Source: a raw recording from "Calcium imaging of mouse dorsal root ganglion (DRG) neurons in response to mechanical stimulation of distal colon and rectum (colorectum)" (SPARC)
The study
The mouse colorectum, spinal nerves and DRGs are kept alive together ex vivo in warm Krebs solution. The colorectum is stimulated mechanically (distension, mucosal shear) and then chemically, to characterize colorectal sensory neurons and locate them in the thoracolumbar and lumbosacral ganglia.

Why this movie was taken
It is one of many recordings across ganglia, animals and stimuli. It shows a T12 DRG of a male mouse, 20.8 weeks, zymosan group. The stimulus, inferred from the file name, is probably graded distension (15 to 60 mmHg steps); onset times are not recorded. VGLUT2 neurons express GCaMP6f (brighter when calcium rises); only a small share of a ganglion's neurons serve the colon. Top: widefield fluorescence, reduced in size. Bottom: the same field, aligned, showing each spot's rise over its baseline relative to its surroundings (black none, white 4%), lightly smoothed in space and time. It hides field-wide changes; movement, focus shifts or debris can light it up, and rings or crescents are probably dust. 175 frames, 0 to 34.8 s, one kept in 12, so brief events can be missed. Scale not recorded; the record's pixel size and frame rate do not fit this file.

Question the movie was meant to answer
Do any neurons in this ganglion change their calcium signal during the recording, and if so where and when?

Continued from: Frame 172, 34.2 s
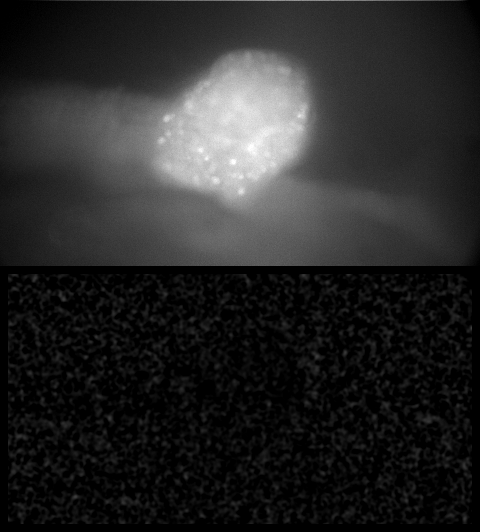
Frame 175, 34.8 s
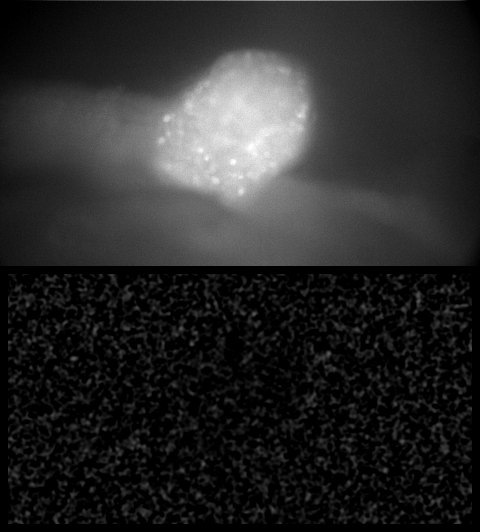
The ganglion ends the recording silent: no soma takes up detectable calcium between 34.2 and 34.8 s, extending the pause to about 3.4 s. At 34.8 s the flicker coarsens over the tissue-free background as well as the ganglion, so it is noise, probably from less smoothing at the last frame, and not neurons starting to fire. The dark patch over the second neuron is harder to see in that noise but still lies below its surroundings; a slight upturn there in the last frame is too small to call a new burst.

Over the whole recording one neuron dominates: the second cell, which fired briefly near 2.8 and 4.5 s and then in repeated bursts from about 7 to 31 s without fully clearing its calcium between them. The first neuron was active only in the opening 8 s, the third soma twice before 11.4 s, the margin and edge cells mainly around 13 to 16 s, and the deeper neuron from about 21.5 to 29.8 s. Most others stayed locally quiet. Their mostly unsynchronized timing fits intermittent spontaneous discharge, but afferents with different stretch thresholds or adaptation remain possible. Without stimulus times, none can be identified as colonic.

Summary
A T12 DRG neuron's soma takes up calcium when spikes invade it and open voltage-gated channels; pumps and buffers then clear the load, and GCaMP6f reports the balance. Here six sites loaded and cleared calcium in separate bursts while most of the ganglion stayed locally quiet. The first neuron, beside the broad nerve trunk, was already raised at 0.0 s, nearly cleared by 4.8 s, fired once more at 6.0 s and was then silent. The second, farther in, dominated: brief transients near 2.8 and 4.5 s, then repeated discharge from about 7 to 31 s, with long bursts at 7.4–13, 14–17 and 20–26 s and short ones near 18.3, 28 and 30.4 s. A third soma fired near 3.8 and 10 s. A margin cell and an edge cell peaked near 13.6 and 14.0 s. A separate deeper neuron was active from about 21.5 to 29.8 s. From 31.4 s none was detectably active.

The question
Yes: several neurons change their calcium, all within the ganglion and mostly in its nerve-trunk half. The clearest are the first neuron (0.0 s), the second (strongest at 24.5 s, about 11% above its opening level) and the deeper one (27.0 s). Their compact, fixed spots, in a ganglion that hardly moved, fit somatic activity better than debris or movement. The third, margin and edge cells are weaker but also clear; the third and margin sites were active again, at other times, in a second distension recording of this ganglion. The faint broad patch at the start is not a convincing response. The movie answers where and when well for local rises, but field-wide changes are hidden, one frame in 12 is kept, and nothing ties activity to distension or the colon.

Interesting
1. One neuron stays loaded for about 24 s. Between bursts the second neuron's fluorescence stayed about 3–4% above its opening level and fell to about 1% only after 31.4 s, so sparse firing or slow clearance probably filled the gaps (fairly sure of the signal, less of the cause). In the lumbosacral version of this preparation four pressure steps last 5 s each, and GCaMP6f resolves single spikes up to about 4 Hz [PMC6513768]; the span could suit such a series, but the bursts do not mark four steps (guess). The cell was also briefly active in the shear recording, which fits ongoing discharge or an afferent sensitive to both stimuli. Pressure-synchronized, full-rate recordings, zymosan and saline animals, and blocking the peripheral nerve would separate these; lidocaine on the nerve silenced most spontaneous DRG transients in inflamed mice [PMC11017743].

2. Overlapping but unsynchronized neighbours. From 26.0 to 27.0 s the second neuron cleared while the deeper one rose. Independent firing is likeliest; different adaptation or indirect coupling through satellite glia is possible (low confidence). Cross-correlation over many repeated trials, then gap-junction block, would test this.

3. Resting brightness is a poor guide to activity. Of the ten or so brightest resting somata only one, the margin cell, coincides with an active site (moderately sure, given the reduced image). The others may simply express more indicator, or be unhealthy. Nerve stimulation or brief high potassium, with a second, calcium-independent label, would show whether they can respond.

